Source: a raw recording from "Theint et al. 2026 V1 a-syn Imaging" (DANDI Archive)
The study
Lewy body dementias involve alpha-synuclein aggregates in cortical neurons and impaired visual perception. The authors inject primary visual cortex (V1) of Thy1-jRGECO1a mice with alpha-synuclein pre-formed fibrils, which seed aggregates, or a control solution, and image the awake mice through a cranial window over the following months.

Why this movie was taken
It is one of many recordings of spontaneous or grating-evoked activity. Here the awake, head-fixed mouse faces a black screen 4 months after injection; the file does not say which injection it received. Two-photon imaging in upper-layer V1 shows jRGECO1a, a red calcium indicator that brightens when neurons and their processes fire; aggregates are not reported. Left: fluorescence. Right: dF/F against each pixel's 30th percentile in this clip, 0% (black) to +96% (white), smoothed; faint flickering grain is photon noise. Pixels are 1.1 µm. The clip covers 59.6 s (150 frames, 0.4 s apart, each averaging 4 raw frames at 10 Hz), one fifth of the recording. Frames were rigidly aligned; motion in depth and bleaching are uncorrected. The picture may be rotated or mirrored.

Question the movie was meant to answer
What spontaneous activity do V1 neurons show without a visual stimulus, and does it differ between fibril-injected and control mice?

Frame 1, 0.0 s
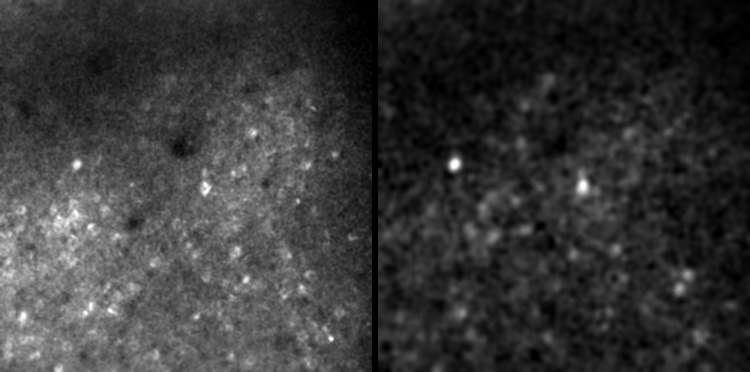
This is upper-layer visual cortex in an awake mouse, where excitatory neurons sit in a dense mesh of dendrites and axons. In Thy1 lines the indicator is carried mainly by pyramidal cells [PMC6181368]. Each spike opens voltage-gated calcium channels; calcium binds jRGECO1a, which brightens quickly and, in V1 of these mice, loses half its signal in about 0.11-0.18 s [PMC6181368], so a burst outlasts its spikes only briefly. With only a black screen, firing must come from recurrent cortical input, thalamic input and the animal's arousal or movement. The experiment asks whether seeded alpha-synuclein aggregates alter this firing; this animal's injection is unknown, so one clip cannot answer that.

At the start a few neurons fire strongly on top of a diffuse, tissue-wide rise. Two well-separated, soma-sized sources stand far above their own baselines, probably neurons that have just fired bursts; one has a short extension that may be a proximal dendrite or a neighbouring process. Many other cells are weakly raised, and the tissue as a whole sits about 15% above baseline. Shared synaptic input to the neuropil could do this, but poorly labelled tissue is raised almost as much and somata look slightly blurred, so movement or focus probably contributes. A compact bright spot near one corner shows little dF/F, so its brightness reflects resting signal, expression or perhaps autofluorescence rather than new firing. The round dark gaps are probably blood vessels, which lack indicator.

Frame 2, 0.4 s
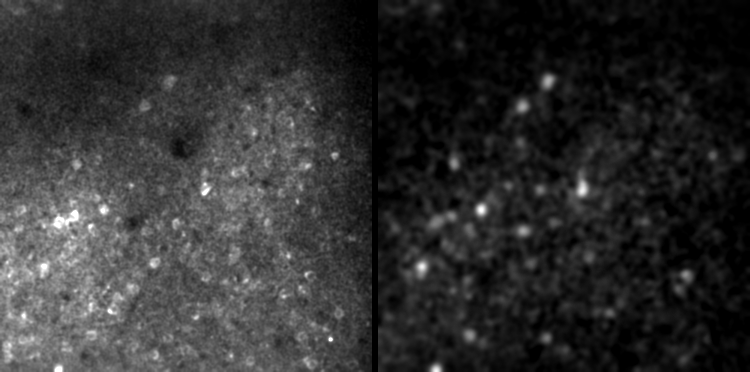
Strong firing has passed to a different set of neurons while the tissue-wide signal recedes. About half a dozen soma-sized sources now stand clearly above baseline, mostly across the side of the field that holds the earlier isolated bright cell, including two neighbours that were only faintly raised before. They have probably just fired, but 0.4 s frames cannot show in what order, or whether shared input or chance made them coincide. They brighten as the diffuse signal falls from about 15% to 9%, so they are not simply part of that glow.

The isolated cell has lost about half of its signal, as expected if its burst ended and calcium was pumped out and buffered. The central cell stays high with its short extension, so it either kept firing or had a larger calcium load to clear. In the lower pair of adjacent cells, one fades while the other mostly holds, which argues for separate activity in close neighbours.

Several cells now appear as rings, consistent with indicator excluded from the nucleus; a small focus shift could contribute to these changes.

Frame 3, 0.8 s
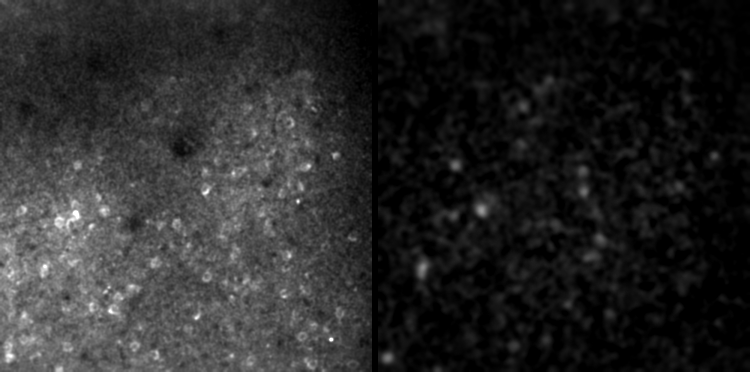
The small episode of firing is subsiding, and few new cells have replaced those that were active. Most of the neurons that stood out at 0.4 s have dimmed within one frame, including the upper neighbouring pair and the central cell. This is what jRGECO1a should show once spiking stops and pumps and buffers lower cytosolic calcium. The surrounding neuropil is slightly darker too, so dendrites and axons may also be quieter.

The cells do not all fall together. Two on the more active side keep part of their signal and a third is nearly unchanged, while others drop to baseline, suggesting different calcium loads or a few later spikes. Only weak new sources appear.

Some of the loss may not be calcium: several somata now show sharper rings and others have faded from raw fluorescence, consistent with a small depth shift. The central cell's extension now looks like a separate spot, favouring a neighbouring structure over its own dendrite.

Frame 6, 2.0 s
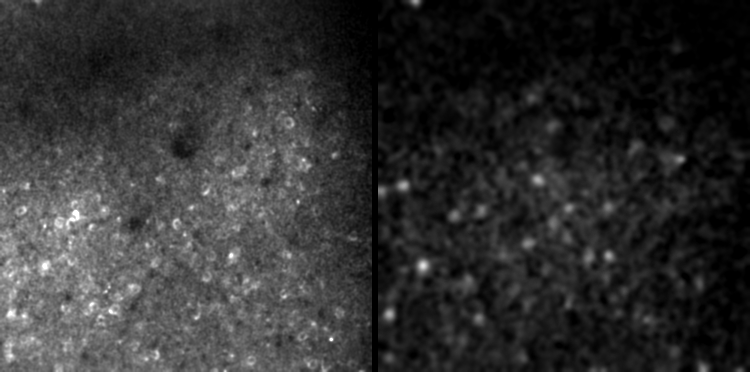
The network resumes sparse firing, and several neurons of the 0.4 s group fire again alongside new ones. The central cell just beyond the larger vessel, which had faded at 0.8 s, peaks again at 1.2 s and has lost more than half of its signal by 1.6 s. Its ring-shaped soma stays visible in raw fluorescence, so falling calcium after a brief burst explains this drop better than loss of focus.

At 1.6 s two more members of the earlier group, both on the densely labelled side, rise again: one fades by 2.0 s while the other stays bright, which suggests renewed and then sustained firing. A different neuron across the field also brightens strongly at 1.6 s beside a weaker neighbour; by 2.0 s it has dimmed while the neighbour holds. New cells appear too, including one near the centre. Return of the same cells within a second or so suggests that shared input outlasts the first burst, though their dip at 0.8-1.2 s may be partly a focus change.

From 1.6 s the neuropil brightens slightly, to about 10% at 2.0 s, more in labelled than in poorly labelled tissue. Dendrites and axons may be sharing a weak rise in input, perhaps with arousal, but a small depth shift could also contribute.

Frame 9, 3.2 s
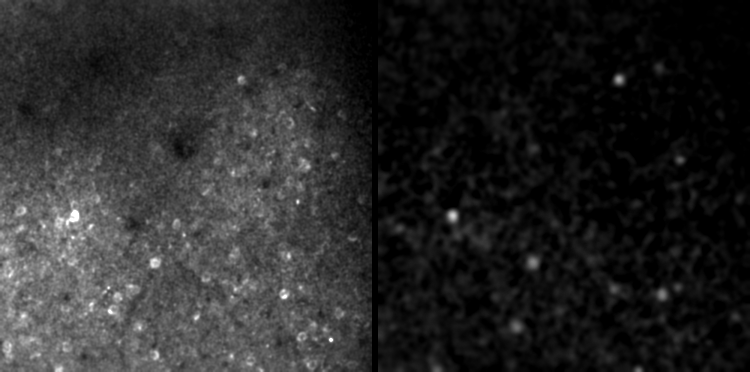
The weak, shared activity of 2.0 s gives way to strong firing in a few scattered neurons. Most of the dim cells near the centre fall away by 2.8 s. Two neighbours there part company: one fades by 2.4 s while the other rises slightly, then decays to baseline by 3.2 s.

A neuron in the bright cluster on the densely labelled side rises sharply at 2.4 s and is still raised at 3.2 s, suggesting further spikes or a slowly cleared calcium load. Another, on the opposite side, is weakly raised at 2.4 s, peaks at 2.8 s and has lost most of its signal one frame later, as after a short, intense burst. A neuron at the edge of the labelled tissue brightens at 2.8 s, and another near the centre at 3.2 s. This scatter argues against a spreading wave.

The neuropil darkens too, probably from less shared input. However, a thin dark line, likely a capillary, becomes clearer, so a depth shift may contribute.

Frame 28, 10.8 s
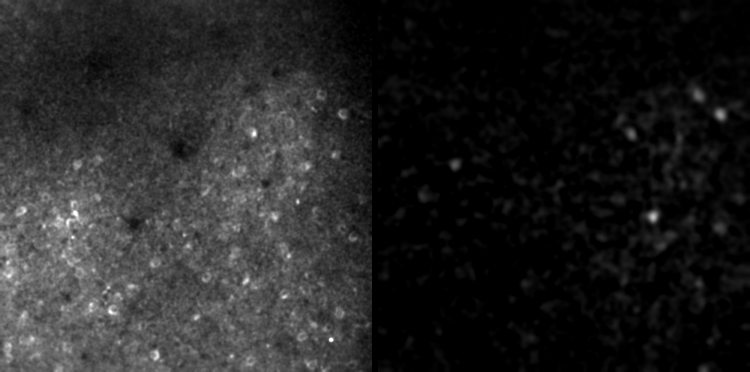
The network alternates between near-silence and short episodes of sparse firing, and some neurons take part more than once. By 4.4 s most of the earlier sources have decayed. At 5.2 s two distant neurons on opposite sides of the larger vessel brighten strongly: one above the bright cluster, the isolated cell of the opening frame, which is already fading at 5.6 s, and one across the vessel, which peaks then. A bright-cluster neuron joins at 5.6 s. This onset falls in a strongly blurred frame, so movement may have driven arousal, shifted these cells into the focal plane, or both. At 7.2 s they have faded, other cells are moderately raised, and neuropil brightens across much of the tissue, suggesting broad but weak synaptic input. By 8.4 s both are low again, and at 8.8 s a single distant neuron fires.

The isolated cell fires again at 10.0-10.4 s. At 10.8 s it is fading as a new group appears, mostly on the side across the vessel, where its former partner is only beginning to climb. The two cells are therefore out of step this time, which weakens the case that they share one input. The pair at the tissue edge is less certain: their ring-shaped somata newly appear beside dark spots that were not evident before, so a depth shift may contribute.

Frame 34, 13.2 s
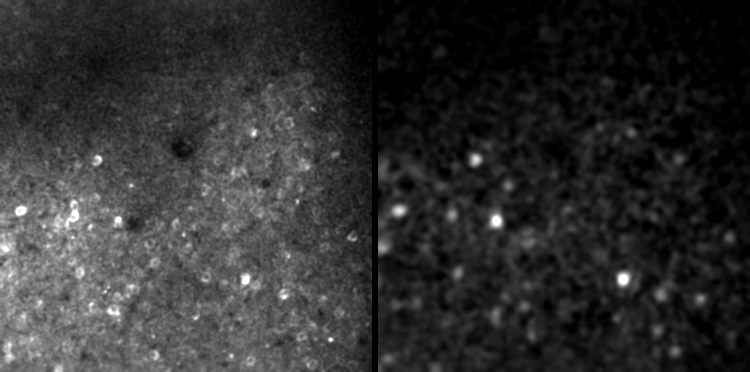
The network falls nearly silent for over a second, then re-enters a stronger episode of firing. Most of the 10.8 s group has decayed by 11.2 s, except one neuron across the vessel that peaks then, and from 11.6 to 12.4 s only weak, scattered signals remain. At 12.8 s one neuron on the densely labelled side brightens intensely within a single frame. By 13.2 s it keeps less than half of that signal and its ring-shaped soma is still visible, as expected after a brief burst rather than loss of focus.

Other neurons then take over. A cell beside the smaller vessel, weakly raised at 12.8 s, becomes strongly active, while three others, including one well across the tissue, rise sharply. Neuropil on the densely labelled side brightens with the first neuron, to about 8% at 12.8 s and 13% at 13.2 s, while poorly labelled tissue stays within a few per cent of baseline. That regional difference favours synaptic input, perhaps linked to arousal, which may be recruiting this scattered group, over a focus or brightness change.

The tissue-edge pair has lost both its signal and its clear rings, and the nearby dark spots have faded, which strengthens the suspicion of a depth shift at 10.8 s.

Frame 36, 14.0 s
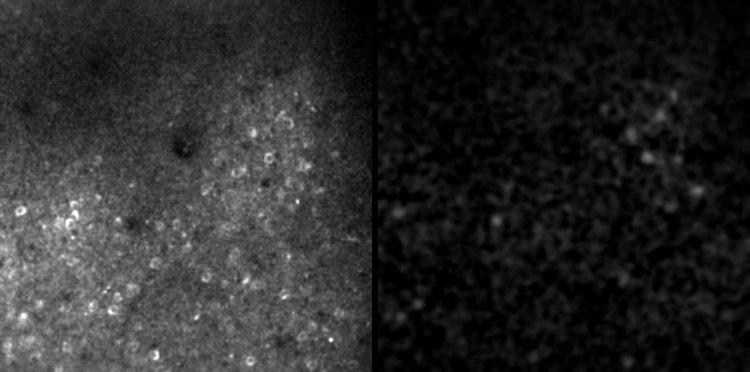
The firing episode ends, and its neurons clear their calcium at different rates. At 13.6 s most weaker cells have dimmed, but the neuropil still holds at about 9%, so shared input probably persists while fewer neurons reach threshold. One strongly active neuron on the densely labelled side loses most of its signal in that single frame. The cell beside the smaller vessel, the one well across the tissue and a third near the edge of the field stay raised, probably through later spikes. By 14.0 s these too are low, with the vessel-side cell keeping a weak remnant, and the neuropil on the densely labelled side has now fallen as well.

This last drop is probably not all calcium clearance. A ring-shaped soma at the far tissue edge gives way to a thin process, and new rings sharpen beyond the larger vessel, so the imaged plane has probably shifted in depth. The cluster of weak dF/F sources appearing there at 14.0 s overlaps those newly sharp somata, so it may reflect focus rather than a new group firing.

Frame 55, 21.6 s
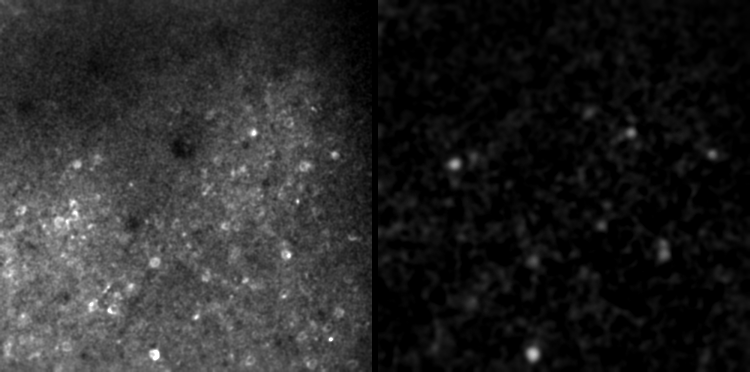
Activity comes in separate waves of firing neurons, and the strongest moment is a scattered burst just before the interval ends. A second, weaker wave at 14.4-14.8 s involves about ten cells and a broad neuropil rise. At 16.4 s one neuron stands out against an otherwise quiet network. At 17.6 s a neuron in the bright cluster fires, joined at 18.0 s by another toward the field's edge; it stays intense to 18.8 s and is fading by 19.2 s, when a neuron below the cluster, active from 18.4 s, dominates. The two overlap, and their order does not prove that one drives the next.

Neuropil brightens from 17.6 s, is broadly raised at 19.2 s with a neuron beyond the larger vessel, then collapses within one frame. The lower neuron dims with it but is bright again at 20.4 s, suggesting further spikes.

A neuron across the vessel fires at 20.8 s. At 21.2 s it is joined by the strong 16.4 s neuron, a far neuron that was weakly raised at 16.4 s and several others, as the whole tissue brightens by about 11%. Poorly labelled tissue rises as much and somata blur, so movement probably accompanies this event; arousal and artefact cannot be separated. By 21.6 s all three are fading and a different neuron at the field's edge leads.

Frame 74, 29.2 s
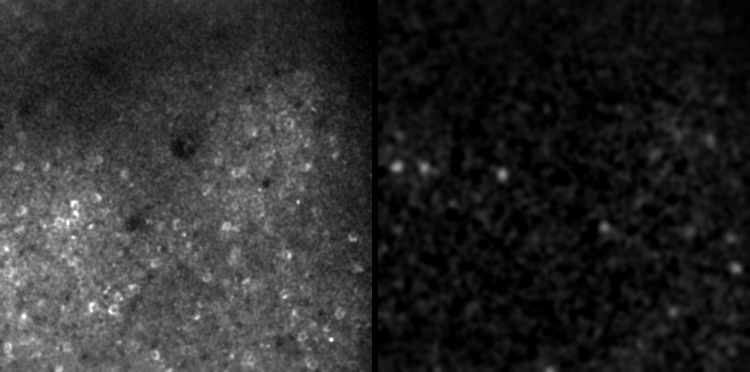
The firing episode rekindles in one neuron, fades into near-silence, then restarts abruptly in distant cells. The neuron on the densely labelled side that was fading at 21.6 s brightens intensely again at 22.4-22.8 s, so it probably fired a second burst, while the neuron at the field's edge loses most of its signal. Several scattered cells are weakly raised too. The neuron across the vessel fires again at 23.6 s, though that frame is blurred. By 24.4 s nearly all have decayed.

At 26.4-26.8 s the network is at its quietest so far, probably because shared input has waned. The drop reaches even the poorly labelled tissue, so a focus or brightness change may add to it.

At 27.2 s firing returns within one frame: a neuron far across the tissue becomes intense and stays high at 27.6 s, several cells on the densely labelled side are moderately raised, and the tissue-wide signal jumps from about -2% to 9%. By 28.0 s that leader has faded and two other distant neurons are active, one in the bright cluster. By 29.2 s a scattered group has taken over. It includes a central cell that was also active at 21.2 and 22.4 s, suggesting renewed firing. Three others lie near the labelled tissue's border; at least one shows a newly clear ring, so a depth shift may contribute.

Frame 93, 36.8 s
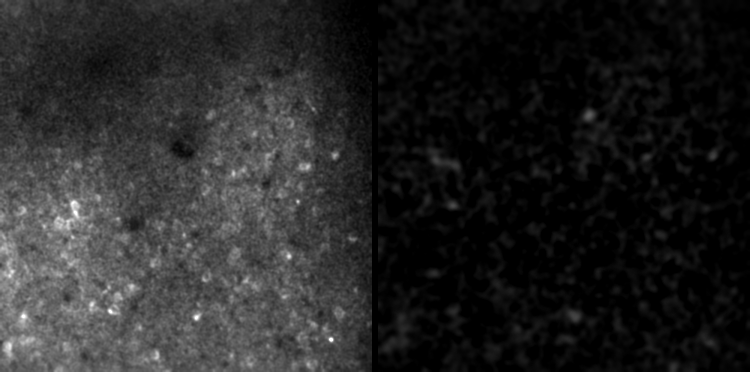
Strong firing passes through single neurons, a blurred tissue-wide rise follows, and the network then falls back to near-silence. Near the border of the densely labelled side, one neuron climbs from 29.6 s and fires intensely at 30.4-30.8 s. Its ring-shaped soma was already in plane at 29.2 s, so a burst explains this better than focus. By 31.6 s it keeps only a weak remnant, a neighbour is moderately raised, and a distant neuron beside the compact corner spot brightens strongly, then is quiet by 32.8 s.

At 32.8 s activity is weak, apart from a soma-sized source in the poorly labelled corner that persists faintly to 34.4 s. A neuron low on the densely labelled side fires at 33.2 s, and at 33.6 s many cells and the whole tissue rise together, by about 10%. Rings turn into blurred, filled profiles in these frames and poorly labelled tissue rises just as much, so the brain has probably moved; shared input linked to that movement may add to the rise but cannot be separated from it. By 34.4 s a few separate neurons stand out, and from 34.8 to 35.6 s almost none do.

Neuropil and a few cells recover weakly at 36.4 s. Many rings sharp at 29.2 s, including the central cell's, are still blurred or gone at 36.8 s, so a depth shift probably hides or mimics some activity.

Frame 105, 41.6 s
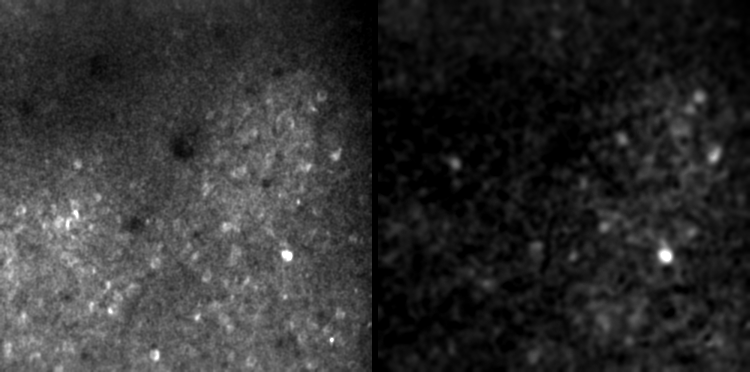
Firing leaves near-silence through a few neurons on the densely labelled side, then shifts across the tissue. From 37.2 s three of them rise; by 37.6 s a neuron below the bright cluster fires strongly while a cluster neuron is only moderately raised. The cluster neuron becomes intense by 38.4 s and is still high at 39.2 s, while the lower one has decayed. By 40.0 s the cluster neuron is quiet and the lower one has brightened again, so it probably fired a second burst. These are the two cells active at 17.6 to 19.2 s, and the reversed order argues against a fixed sequence. The third neuron, above the cluster, is raised at 37.2 s, fires again from 39.6 s and peaks at 40.4 s as the strongest cell in the field.

By 40.8 s most have faded. At 41.6 s a distant neuron fires intensely; its soma was already in plane at 36.8 s, and a short extension may be a proximal dendrite. Neuropil there rises by about 17% against 5% on the densely labelled side, with several nearby cells, which suggests regional synaptic input. Newly sharp rings at the tissue edge and some overall blur mean a depth shift may inflate the weaker signals.

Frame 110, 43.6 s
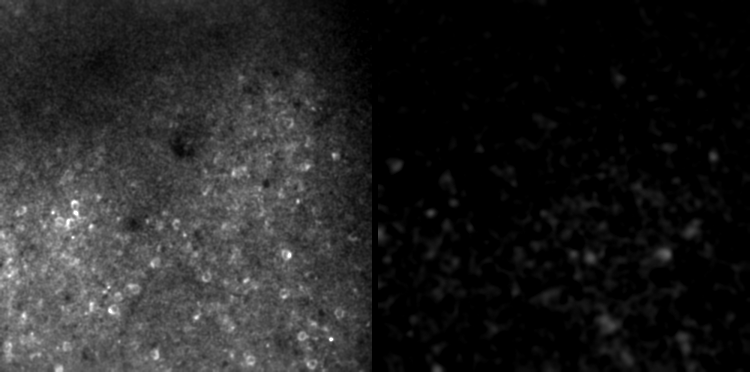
The regional episode lasts about two seconds, with intense firing in a few separate neurons, and then collapses into near-silence. At 42.0 s a neuron at the tissue edge, already active at 41.6 s, peaks and is weak by 42.4 s, with its soma still visible, as expected after a short burst. The neuron beside the compact corner spot that was active at 31.6 s stays intense from 42.0 to 42.4 s, then drops over the next two frames. Its soma also becomes hard to see, so defocus may exaggerate that fall.

The intense 41.6 s neuron dims, then rebounds at 42.4 s, suggesting a second burst, although motion could produce the dip. Its ring remains in plane as calcium falls. The suspected dendrite now looks doubtful, because the side signal changes direction by 42.8 s.

The diffuse signal holds at about 8-10% from 41.6 to 43.2 s, strongest at first on the side of these neurons and evening out later, as sustained regional input would do. At 43.6 s it falls to baseline in a single frame, even in poorly labelled tissue. Input probably ends, but sharper rings in several areas suggest that a depth shift contributes.

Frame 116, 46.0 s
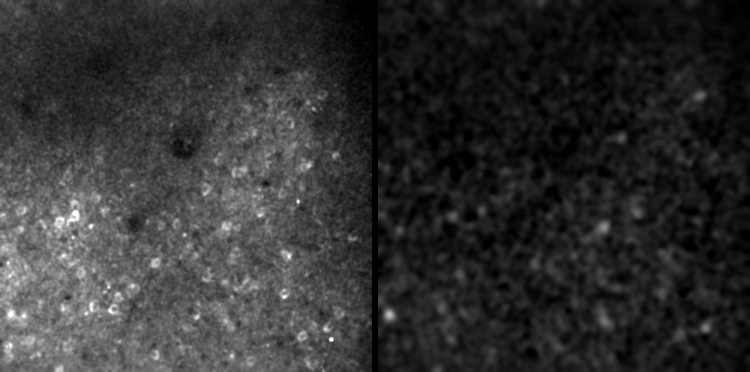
The network sinks into its deepest quiet in these frames, then restarts through brief bursts in a few neurons on the densely labelled side. A weak, diffuse neuropil flicker at 44.0 s does not build, and by 44.8 s almost nothing is above baseline. Shared input has probably waned, but the loss extends into poorly labelled tissue, so focus or brightness may exaggerate it.

At 45.2 s a neuron above the bright cluster fires and stays raised through 45.6 s. Two neurons below the cluster then brighten strongly within one frame. By 46.0 s the first and one of the pair are near baseline, while the other keeps a weak remnant. Both of the pair's somata remain in plane, so calcium clearance after short bursts explains their fall better than defocus.

A neuron at the field's edge now leads, with weaker, scattered companions. Those near the centre and at the tissue edge have newly clear rings, so a depth shift may inflate them. The diffuse rise is similarly ambiguous because it reaches poorly labelled tissue.

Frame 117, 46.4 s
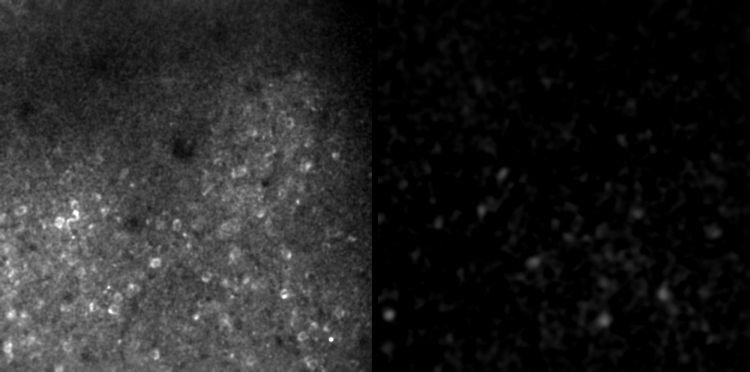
The restart stalls: diffuse activity collapses within one frame and only a few neurons stay above baseline. The neuron at the field's edge is dimmer but still clearly raised, as expected if its burst has ended and calcium is being cleared. Below the centre, one source raised at 46.0 s persists slightly brighter. Two other neurons newly rise, one of them nearer the densely labelled side. Both somata were already in plane at 46.0 s, so modest firing is a reasonable explanation. These cells lie well apart, so this still looks like sparse activity rather than a spreading wave.

The central and tissue-edge cells lose their signal just as their clear rings blur or vanish. That strengthens the suspicion that a depth shift inflated them at 46.0 s. The neuropil loss extends even into poorly labelled tissue, so waning shared input is possible, but focus or brightness probably accounts for part of it.

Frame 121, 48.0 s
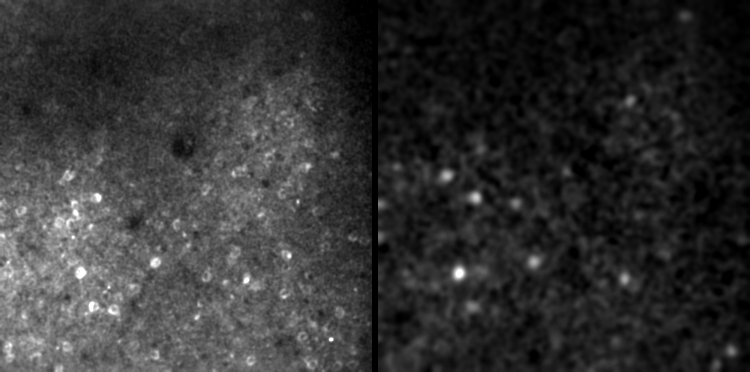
After one more near-silent frame at 46.8 s, the network starts a stronger episode on the densely labelled side. A weak diffuse rise comes first, at 47.2 s, before the strongest somatic firing. It is clearer there than across the larger vessel, as regional synaptic input would produce, but poorly labelled tissue rises by about as much, so a recovery of focus or brightness is an equally good explanation.

At 47.6 s the neuron below the smaller vessel fires intensely. It was weakly raised at 46.4 s and near baseline in between, so this is probably a separate, larger burst. By 48.0 s it has dimmed but remains in plane, as expected from calcium clearance. A neuron beside the bright cluster also brightens at 47.6 s and stays high, while one below the cluster goes from weakly raised to the most intense in the field by 48.0 s. These staggered peaks suggest shared input with individual spike timing.

Another cell above the cluster climbs gradually, but its ring has newly sharpened. The diffuse rise at 48.0 s reaches poorly labelled tissue, so a depth or brightness change may inflate that rise and the weaker distant sources.

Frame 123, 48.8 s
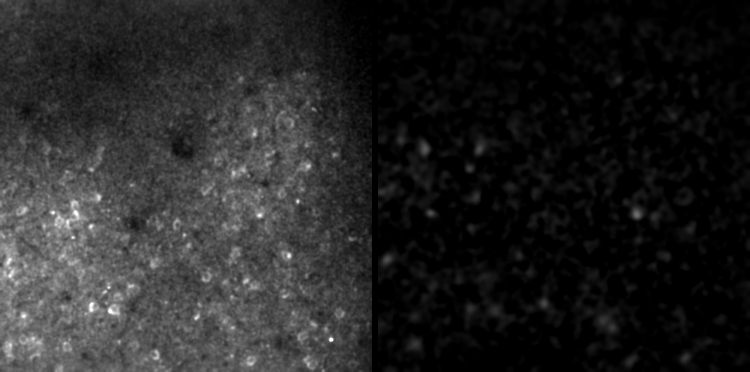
The episode on the densely labelled side ends abruptly, and one distant neuron fires before the network returns to near-silence. By 48.4 s the leading neurons, including the intense one below the bright cluster, have lost much of their signal. Several of their somata remain visible then, so the end of spiking and calcium clearance probably explain much of this fall.

In the same frame a neuron across the tissue, beyond the larger vessel, brightens sharply from near baseline; by 48.8 s it keeps only part of its signal with its soma still in plane, as after a short burst. A ragged source low on the densely labelled side flares in the same frame and is gone in the next; it is less clearly a single soma and may be a process or a shift in plane. Firing therefore appears in separated places rather than advancing through neighbours.

The further drop at 48.8 s reaches poorly labelled tissue, and the intense neuron's soma becomes hard to find while a large ring sharpens elsewhere. Shared input may be waning, but a depth or brightness change probably exaggerates the silence. Weak sources above the cluster, near newly clear outlines, are equally uncertain.

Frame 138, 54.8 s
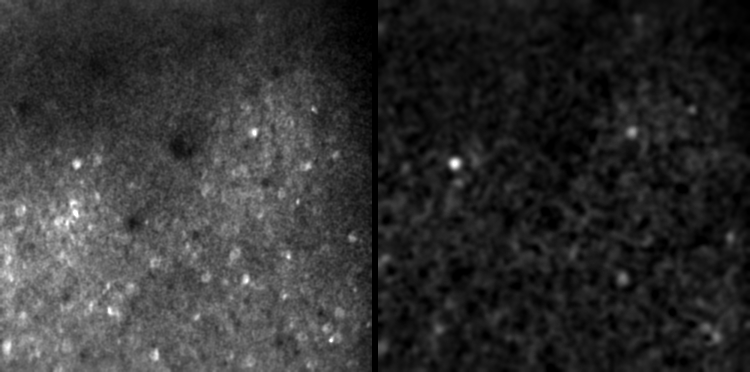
The network stays sparse, with firing passing among separate neurons, and one of them fires twice. After a weak, diffuse flicker at 49.6 s, a neuron above the bright cluster fires intensely at 50.4 s and holds through 50.8 s, so it probably kept spiking. The neuron beside the compact corner spot fires strongly with it at 50.4 s and fades at once, and another at the far tissue edge is moderately raised in both frames. The cluster-side neuron decays to baseline by 52.4 s and fires again at 53.2-53.6 s. The edge neuron rises at 53.6 s too, but it had already risen alone at 52.4 s, so the apparent pairing is loose and may be chance. Between these events, a central neuron and one in the region of the corner spot fire strongly at 52.0 s and decay by 52.8 s, as after brief bursts.

At 54.8 s a different neuron, about two cell widths from the recurring one, dominates; it is the isolated cell that opened the clip. Burst firing is plausible, but many rings have blurred into filled profiles and the compact corner spot is smeared. The brain has therefore probably moved, which may have brought some cells into view and may also inflate the diffuse rise of about 12%, which reaches poorly labelled tissue.

